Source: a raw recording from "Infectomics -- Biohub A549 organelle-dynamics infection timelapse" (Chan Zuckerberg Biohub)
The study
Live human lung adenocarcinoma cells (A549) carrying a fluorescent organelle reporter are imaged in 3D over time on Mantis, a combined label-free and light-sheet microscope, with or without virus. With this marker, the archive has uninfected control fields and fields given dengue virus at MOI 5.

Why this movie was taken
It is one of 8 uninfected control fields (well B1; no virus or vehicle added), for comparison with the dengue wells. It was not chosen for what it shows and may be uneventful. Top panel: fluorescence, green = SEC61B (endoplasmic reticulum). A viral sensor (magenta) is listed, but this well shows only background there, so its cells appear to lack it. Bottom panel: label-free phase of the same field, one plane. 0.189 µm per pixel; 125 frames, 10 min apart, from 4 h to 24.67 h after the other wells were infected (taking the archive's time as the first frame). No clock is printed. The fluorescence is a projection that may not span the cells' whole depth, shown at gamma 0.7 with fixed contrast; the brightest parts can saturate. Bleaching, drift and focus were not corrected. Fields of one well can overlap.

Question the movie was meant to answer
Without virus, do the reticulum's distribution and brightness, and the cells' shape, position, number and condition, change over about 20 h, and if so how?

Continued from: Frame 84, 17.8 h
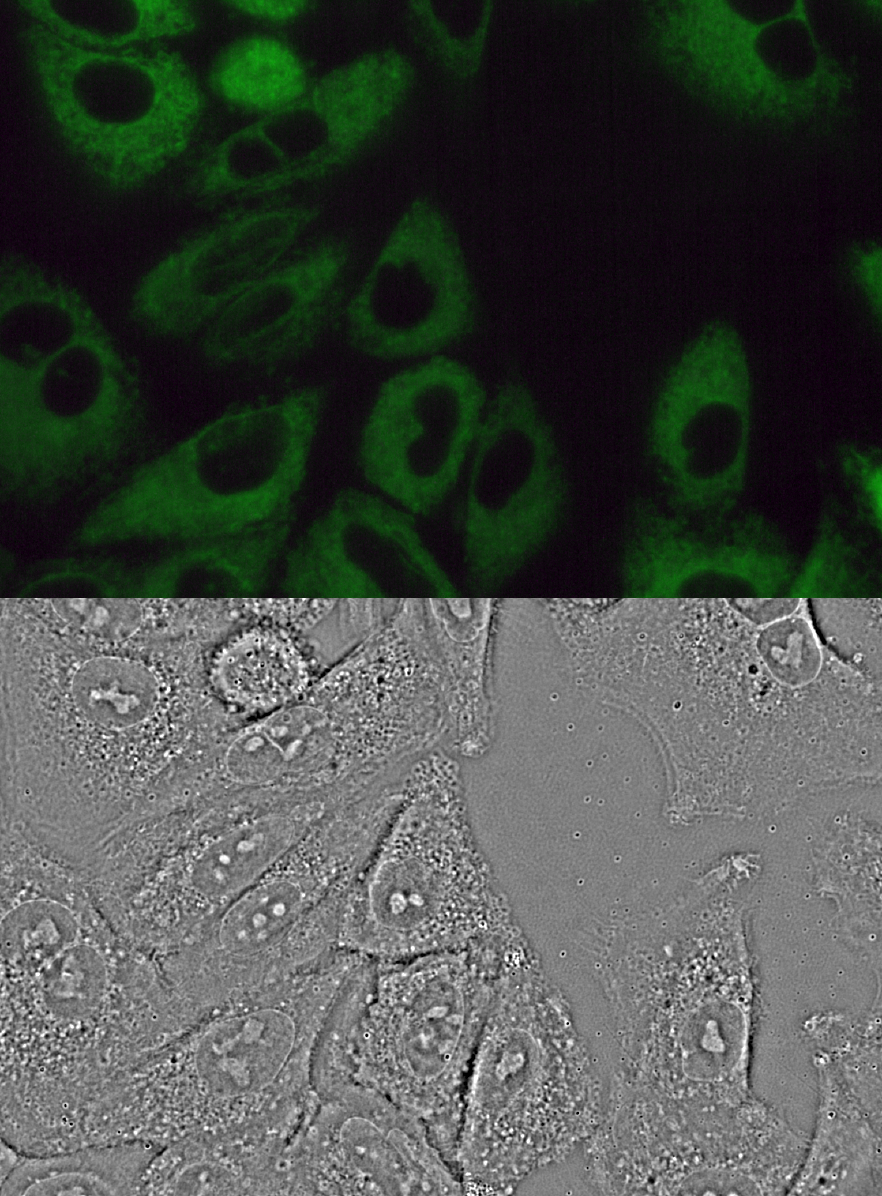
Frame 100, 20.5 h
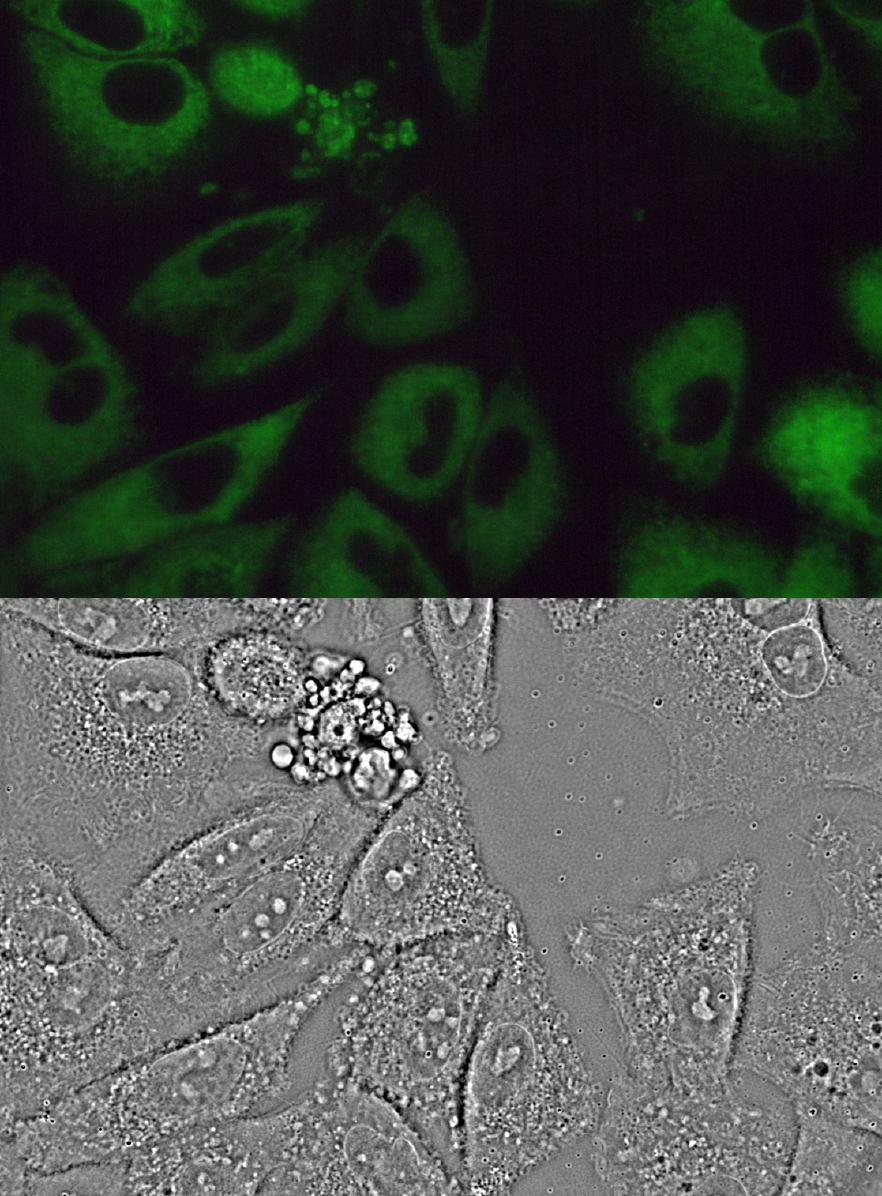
The cell with the bilobed nucleus, beneath the bright, granule-rich cell, dies: the first clear death here, so some loss occurs without virus. At 19.5 h it is still spread, with both nuclear spaces outlined by SEC61B. Ten minutes later it has collapsed into a blebbing body, its ER still ringing a small dark space. By 20.0 to 20.5 h it is a cluster of round, refractile bodies, some SEC61B-positive, so ER membrane is carried into the blebs. This sequence fits apoptosis, in which caspases activate actomyosin contraction and dismantle the cytoskeleton, but no caspase or membrane-integrity marker confirms it, and the trigger is unknown. The granule-rich neighbour stays rounded but intact.

A strongly SEC61B-positive cell, probably the neighbour that earlier touched the isolated cell, advances in from the right from about 18 h. By 18.8 h it is about three times as bright as the isolated cell, similar to cells at the start. Less previous light exposure would explain that, though higher expression or thickness could too. By 20.5 h its lamella, with dark vacuoles near its ER, nears the isolated cell's flank and covers much of the open substrate. The isolated cell's ER shortens as a new ruffled corner forms on its opposite side, perhaps a contact response. The blur at 18.7 h is fluorescence defocus.

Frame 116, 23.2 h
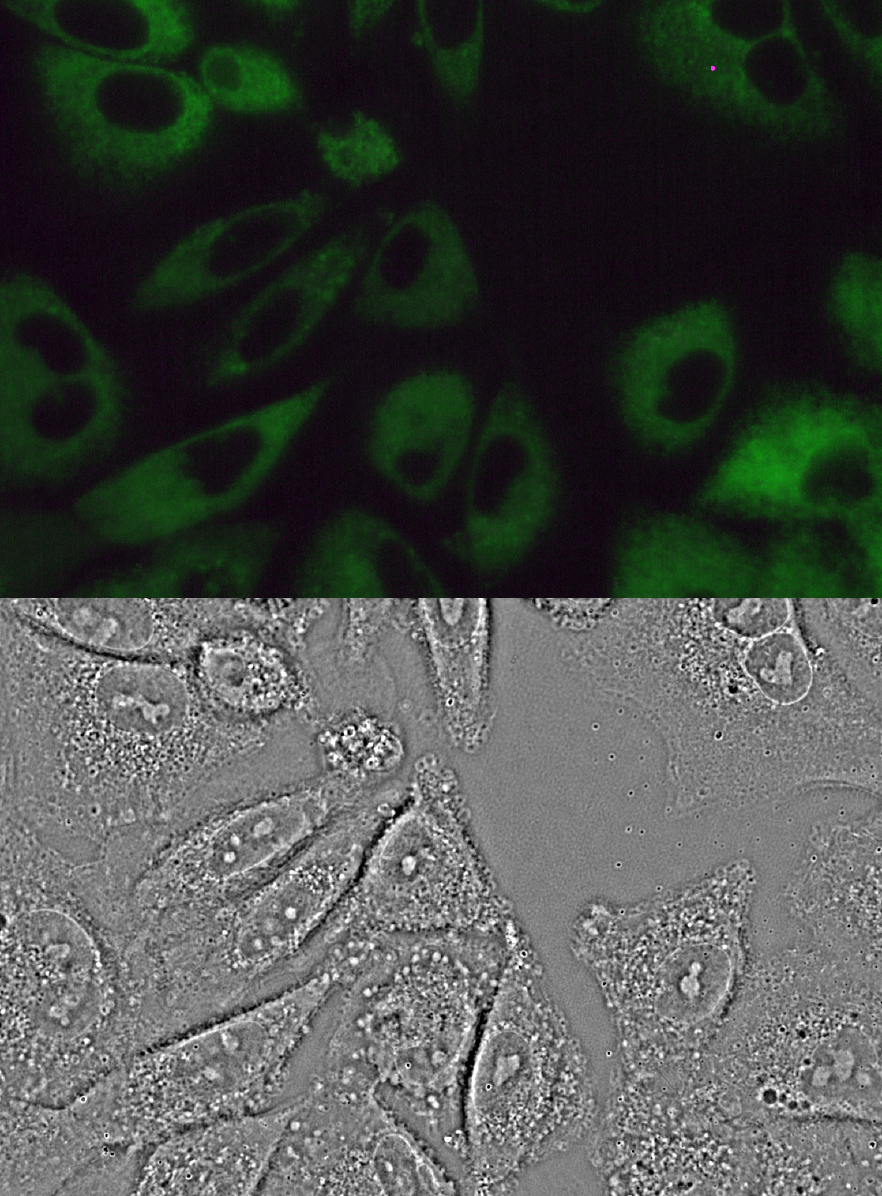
The dead cell's remains pass from an apoptotic cluster to a burst remnant. Between 20.8 and 21.0 h most of the cluster gives way to a single round, refractile body, so many of its fragments were probably blebs still attached. It stays swollen until 22.0 h; at 22.2 h it abruptly turns pale, with thin, empty-looking bubbles around a granular residue, then persists as a smaller, low-contrast mass, still patchily SEC61B-positive. This fits secondary necrosis, in which unscavenged apoptotic cells swell and their plasma membrane fails [PMC5216131], though no permeability dye confirms rupture.

A SEC61B-positive ball, probably a fragment cast off as the cluster condensed, appears at 20.8 h against the cell with the deeply indented nucleus, then shrinks at its edge and is no longer distinct by 22.3 h. Engulfment is possible, but so is breakup or detachment. From 21.7 h ER covers more of that neighbour's nucleus, adding to the compaction it already showed.

From about 22 h the lower of the two slender daughters gains SEC61B-positive puncta, absent from the central cell beside it: ER-phagy, swallowed debris or clustered ER are possible. The granule-rich cell elongates and regains a clear ER-bounded nucleus with visible nucleoli, so its long rounding was not early death. The entering bright cell dims quickly, though it also spreads, and draws its ER into a point beneath the isolated cell, whose brightness holds steady. No division is visible.

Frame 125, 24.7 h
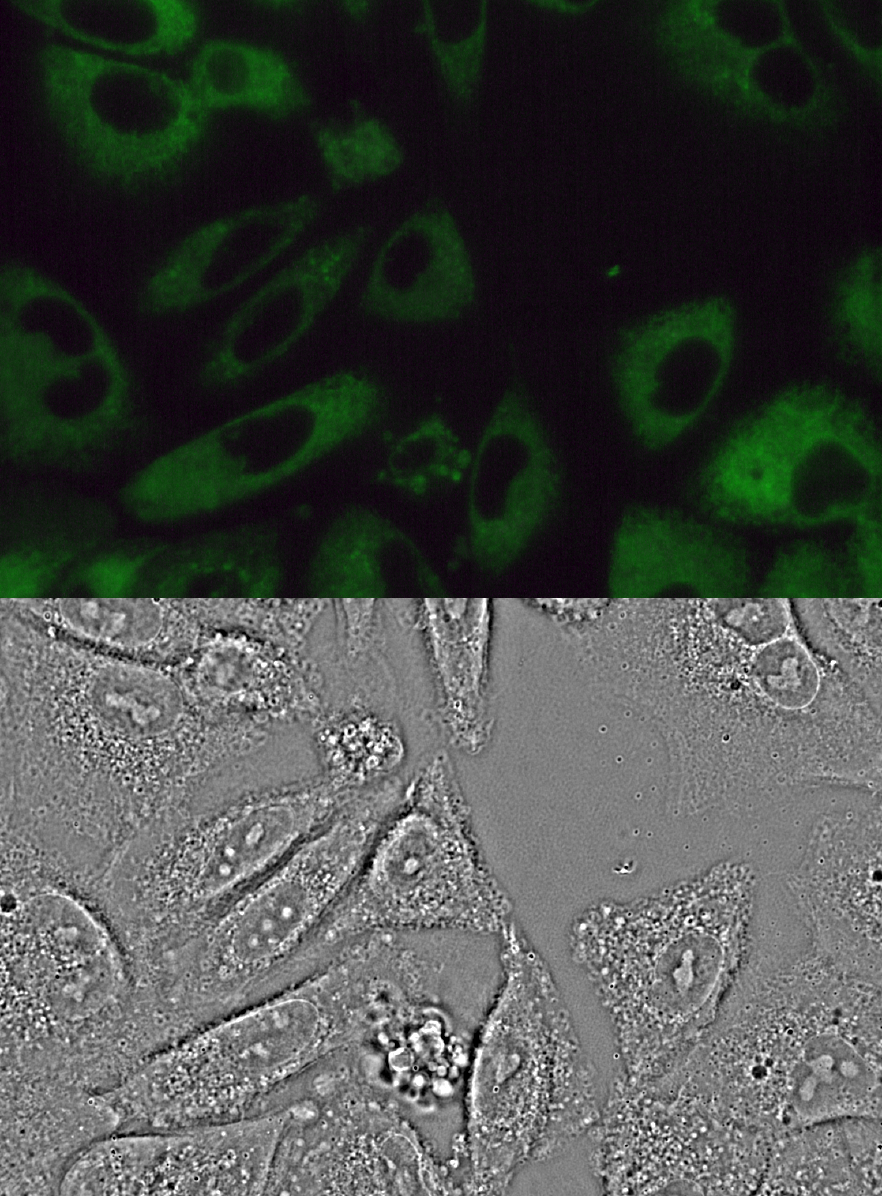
A second cell dies: the compact one whose ER had been covering its deeply indented nucleus. SEC61B still encloses a nuclear space at 23.7 h; by 23.8 h the cell has collapsed onto a ring of ER around a dark centre, leaving radiating retraction fibres, and by 24.0 h it is a cluster of refractile blebs. It resembles the first death and again fits apoptosis, with caspase-driven contraction and fragmentation, though no marker confirms it. By 24.7 h the cluster is tighter, with ER in small bodies around a dark centre. Its contact with debris shows no cause.

The spindle-shaped neighbour to its left replaces its tapered ER tip with a blunt, ER-filled front facing the vacated space between 24.3 and 24.7 h, probably as lost contact lets it spread. The lower daughter keeps its bright SEC61B puncta, mostly clustered at one end. The granule-rich cell partly flattens and keeps its nucleus. The older remnant persists.

Over about 20 h without virus, then, this field shows one clear division and two deaths, and surviving cells keep ER that follows their shape. Two slow changes run beneath this: SEC61B signal ends at about a quarter of its starting level, most likely through bleaching, and the cytoplasm of many cells becomes more granular in phase, perhaps as lysosomes, lipid droplets or other vesicles accumulate.

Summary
The ER in these uninfected A549 cells is a continuous membrane network whose shape follows the cytoskeleton: actin advances the margin, contraction retracts it, and SEC61B-positive ER follows, often with a lag. The triangular cell showed this from 4.2 h, its dense ER leading, its nucleus trailing and a thin ER strand remaining in its tail, until it left the field by about 6 h. Other cells ruffled, repolarized or contracted and respread, often with little net travel.

One cell divided. Its nuclear outline broke down by 5.2 h, and ER packed around the probable spindle region before entering both halves by 5.5 h. ER surrounded the daughters' reforming nuclei by 5.7 to 6.0 h, and several nucleoli were distinct in each by 6.3 h. The daughters were slender by about 17.8 h.

The sheet opened and refilled gaps at 13.8 to 15.2 h. Two cells later collapsed into blebs within ten minutes, at 19.7 and 23.8 h, consistent with apoptosis. The first swelled and apparently burst at 22.2 h. ER stayed in their remains, while surviving cells kept nuclei surrounded by ER.

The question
Partly answered. Without virus, ER distribution changed cell by cell with migration, contraction, division and death, without a shared, lasting reorganization; one daughter gained SEC61B puncta from about 22 h. Many cells moved, and several ended narrower or more elongated. One division, two deaths and traffic across the field's edges changed cell number, so net growth cannot be judged.

SEC61B signal fell to about half by 8 h, a little over a third by 15 h and a quarter by 24.7 h. Three other control fields and one dengue field, sampled alike, also ended at 21 to 29%, and a bright cell that came in at about 18 h lost more than half its signal while the long-exposed isolated cell held steady. Bleaching is therefore the likely main cause, and raw brightness is no measure of ER amount here. Several brief blurs, such as 7.8 h, are defocus. The cytoplasm grew more granular: phase texture rose about a third over ER-filled areas but not over bare substrate. The same fields, including the dengue one, show a similar rise, so it is not a response to virus; culture age, imaging stress and changing cell thickness remain possible. One field cannot establish the control range or dengue-specific effects, although another control field of this well also shows a blebbing cell at 24.7 h.

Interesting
1. The second cell to die lay against debris from the first from 20.8 h, and ER covered more of its nucleus from 21.7 h. Yet it had already drawn into a compact oval by about 17 h, as a surviving neighbour also narrowed, so its contraction began before any debris. Early decline, debris-related stress or coincidence all remain possible. The collapses are clear; apoptosis is probable and any link weak. Caspase and membrane-permeability reporters, with debris added to healthy cells, would test it.

2. The bright, granule-rich cell showed four ER-rimmed compartments at 5.2 h, two at 8 to 11 h and one from 11.8 h, and a rounding, clear by 12.5 h, that partly reversed from about 22 h. Nucleolus-like bodies inside the larger compartments favour nuclear lobes or several nuclei over vacuoles, with some perhaps simply rotated out of view. The rounding could be a survivable stress or adhesion loss. Histone and lamin reporters with adhesion or myosin imaging would help.

3. Dark, ER-excluding vacuoles appeared within minutes near ruffles, notably at 4.2 to 4.3 and 6.5 to 6.7 h. Macropinocytosis is plausible, with moderate confidence, but the binucleate cell's persistent vacuoles may differ. Fluorescent dextran uptake, macropinocytosis inhibition and endolysosomal or lipid markers would distinguish them.

